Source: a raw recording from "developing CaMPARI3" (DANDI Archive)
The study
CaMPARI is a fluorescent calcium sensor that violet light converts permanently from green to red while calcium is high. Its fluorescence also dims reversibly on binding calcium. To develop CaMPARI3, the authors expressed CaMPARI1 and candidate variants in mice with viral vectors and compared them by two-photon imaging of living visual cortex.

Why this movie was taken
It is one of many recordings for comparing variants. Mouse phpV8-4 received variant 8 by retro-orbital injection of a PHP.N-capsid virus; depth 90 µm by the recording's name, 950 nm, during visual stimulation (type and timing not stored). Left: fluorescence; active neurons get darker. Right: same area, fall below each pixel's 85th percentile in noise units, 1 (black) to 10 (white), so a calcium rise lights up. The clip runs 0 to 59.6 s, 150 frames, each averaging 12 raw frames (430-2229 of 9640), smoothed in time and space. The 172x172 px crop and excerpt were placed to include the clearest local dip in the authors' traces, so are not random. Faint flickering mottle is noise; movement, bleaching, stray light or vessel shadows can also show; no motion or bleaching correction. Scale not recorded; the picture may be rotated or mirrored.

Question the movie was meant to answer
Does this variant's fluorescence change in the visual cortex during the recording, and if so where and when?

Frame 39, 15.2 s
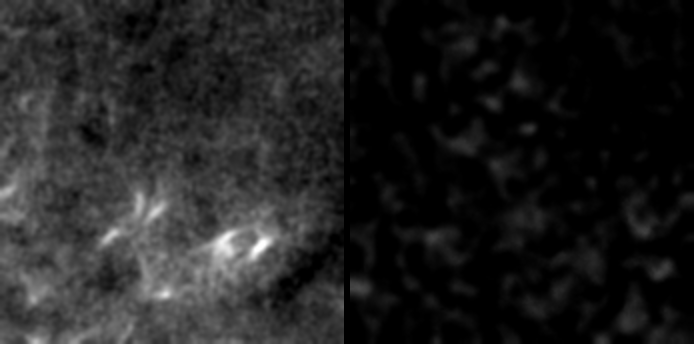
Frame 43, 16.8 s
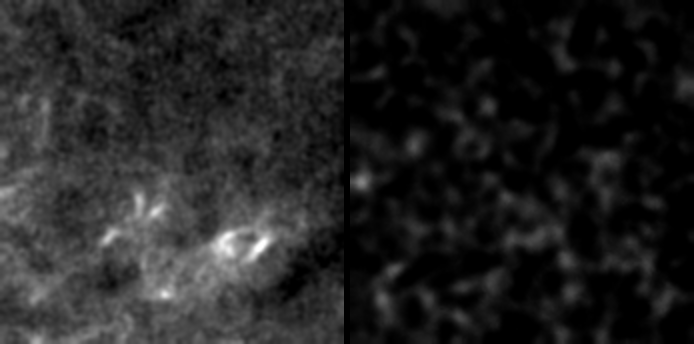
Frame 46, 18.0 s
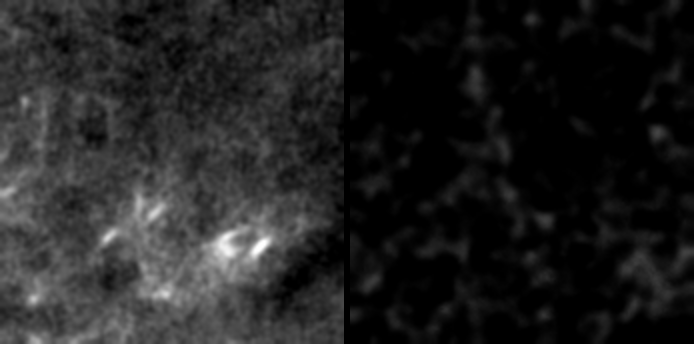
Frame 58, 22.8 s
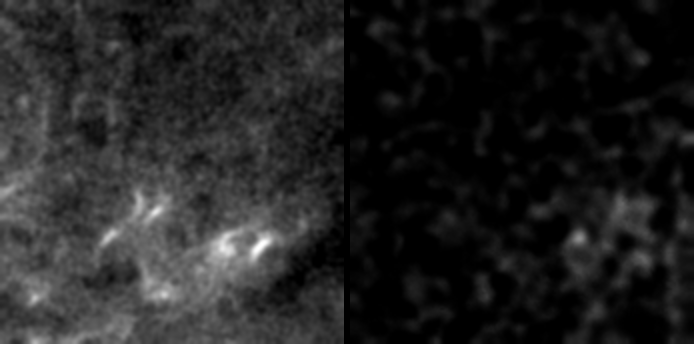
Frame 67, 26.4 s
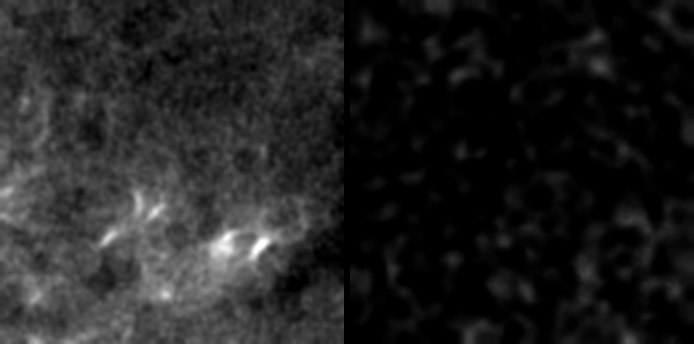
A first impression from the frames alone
Cell-scale dimming, the best candidate calcium response of variant 8. Seen: from about 20 s the soma darkens, and at 23.6 s the dip map shows a solid patch over its far side with a bridge into the neuropil beyond it. This is the largest coherent dip in the clip. The notes put it at about 6% for the soma and 8% for the far side, against about 1% elsewhere, with little shift or blur. Known: CaMPARI sensors dim reversibly when they bind calcium. Inference: spiking or strong synaptic input could cause this, but a depth change or blood absorption remains possible.

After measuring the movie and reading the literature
One side of a bright ring dims slightly
A bright patch in a mouse's visual cortex lost about 5% of its glow for a few seconds and did so again more weakly 17 seconds later; a nerve cell becoming active is the likeliest single cause, but tissue movement, blood flow or chance fluctuation were not ruled out.

The tests that would settle this cannot be run: stimulus times, an inert marker, focal position and the full 9640 raw frames are not available. One test that could be run came out against the claim. In this clip 6 of 676 soma-sized sites fall by 4% or more and 6 of 676 rise by as much, and in noise units the limb (-4.0) is outdone by two other falls and a rise of 4.5. The excerpt was also selected to contain a clear dip, so its size alone proves nothing. Averaging 12 raw frames and smoothing over 0.4 s blur the timing and could turn a brief event into a slower, shallower one, but cannot by themselves place a dip on one structure. The view is one plane, not a projection.

CaMPARI loses green fluorescence on binding calcium, so an active neuron should darken. What is seen is one patch with two dips. The left limb of a bright ring falls 4.7% over frames 58-62 and 6.2% at frame 60 (23.6 s), recovering by 26 s; it falls 3.6% again near frames 101-105. The right bar falls 1.7% and 0.2%, so "the soma darkens" is too wide. The limb still falls about 4% relative to bar or annulus, and 3.5% and 2.8% after neuropil is regressed out. Neuropil up and right of the cell falls about 3%.

Lateral motion predicts under 0.3%. Axial tilt and absorption by blood remain. Neuropil covaries with the limb and leads it by about 0.8 s; a uniform gain fits the dip image slightly better than a limb-only one (0.30 against 0.27); and the fall is slower than the recovery (2.0 and 1.2 s). All three speak against a simple cell response. Against absorption, the bar between limb and neuropil dims less, and the dark band's profile does not change.

The same mouse at 120 um gives a positive control: one whole soma with 6 dips of 3-8.5% over nearly flat neuropil. That is 1 of 5 other movies.

I put a weak calcium transient in one profile at about 45%, axial movement 20%, blood 20%, chance 15%. The cause is untested, and nothing is claimed about variant 8 beyond this patch.

Dimming of V1 neurons expressing CaMPARI1 or CaMPARI2 during gratings at 950 nm is published (PMC9871923), and inert GFP can dim too (PMC12119086). No CaMPARI3 paper was found. Only an unsecured example in a new variant is left.

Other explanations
(a) Small axial displacement or tilt beside the vessel-like band, about 20%. For: bright limb with dim surroundings; z was never measured; neighbouring tissue also changes. Against: the bar keeps its peak (483 to 478 raw) and contrast to the centre (1.233 to 1.225) while the limb falls 460 to 435; shift alone fits the dip image with R2 0.05, defocus alone 0.15. But uniform gain fits 0.30, slightly better than a left-patch gain (0.27), which speaks against a purely patch-restricted event.
(b) Haemodynamic absorption, about 20%. For: neuropil covaries (r 0.63; 0.50 outside the dips) and leads; uniform gain is the best single fit; V1 GFP also falls during gratings (PMC12119086). Against: the bar lies between limb and affected neuropil yet falls less; the dark band's profile is unchanged (minimum 181, 184, 183 raw before, during, after), though a vessel above the plane would not be seen.
(c) Chance fluctuation plus selection of the excerpt, about 15%. For: symmetric extremes (6 falls, 6 rises of 676; strongest rise +4.5 noise units against -4.0). Against: two dips at one bright place.
(d) Lateral motion, bleaching, saturation, display scaling: excluded as main cause.

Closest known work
Nearest: PMC9871923 (passages opened): V1 neurons with CaMPARI1 or CaMPARI2, 950 nm, 30 Hz, drifting gratings; some neurons' fluorescence falls during stimuli, median peak -0.105 (CaMPARI1) and -0.072 (CaMPARI2). Same: sensor family, wavelength, area, sign, order of size. Differs: local AAV, known stimulus times, repeated trials, not variant 8. Its Figure 4A caption announces example single-cell traces (not seen). What is left as new: only one unsecured example in variant 8.
PMC6202339 (passages opened): CaMPARI2 and CaMPARI2-F391W in V1, 950 nm, grating responses of single cells by the Fig. 4b caption; different variants.
PMC12119086 (passages opened): inert GFP in V1 decreases during gratings, attributed mainly to haemodynamic occlusion; shows that such dimming can occur without calcium. Its stated population change at locomotion onset is about 1%, smaller than here.
PMC7318612 (search abstract only): correction of z-motion artefacts.

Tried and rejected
Lateral motion by whole-field and local registration and by simulated shifts: too small. Shift, defocus and gain fits, alone and combined: none decisive (all terms R2 0.41). Vessel dilation in the plane: profile unchanged. Split-half test of the limb: 0.51 overall but 0.22 outside the dips, so no proof of a continuously independent unit. Seed map: partly self-correlation, not relied on. Periodicity: strongest limb period 15.4 s is shared by the bar; no usable stimulus locking. Added check of field-wide falls and rises in all 6 movies: weakened the claim. First motion script failed on a keyword, rerun as a check. Could not be run: stimulus alignment, inert marker, z-position, all 9640 raw frames.

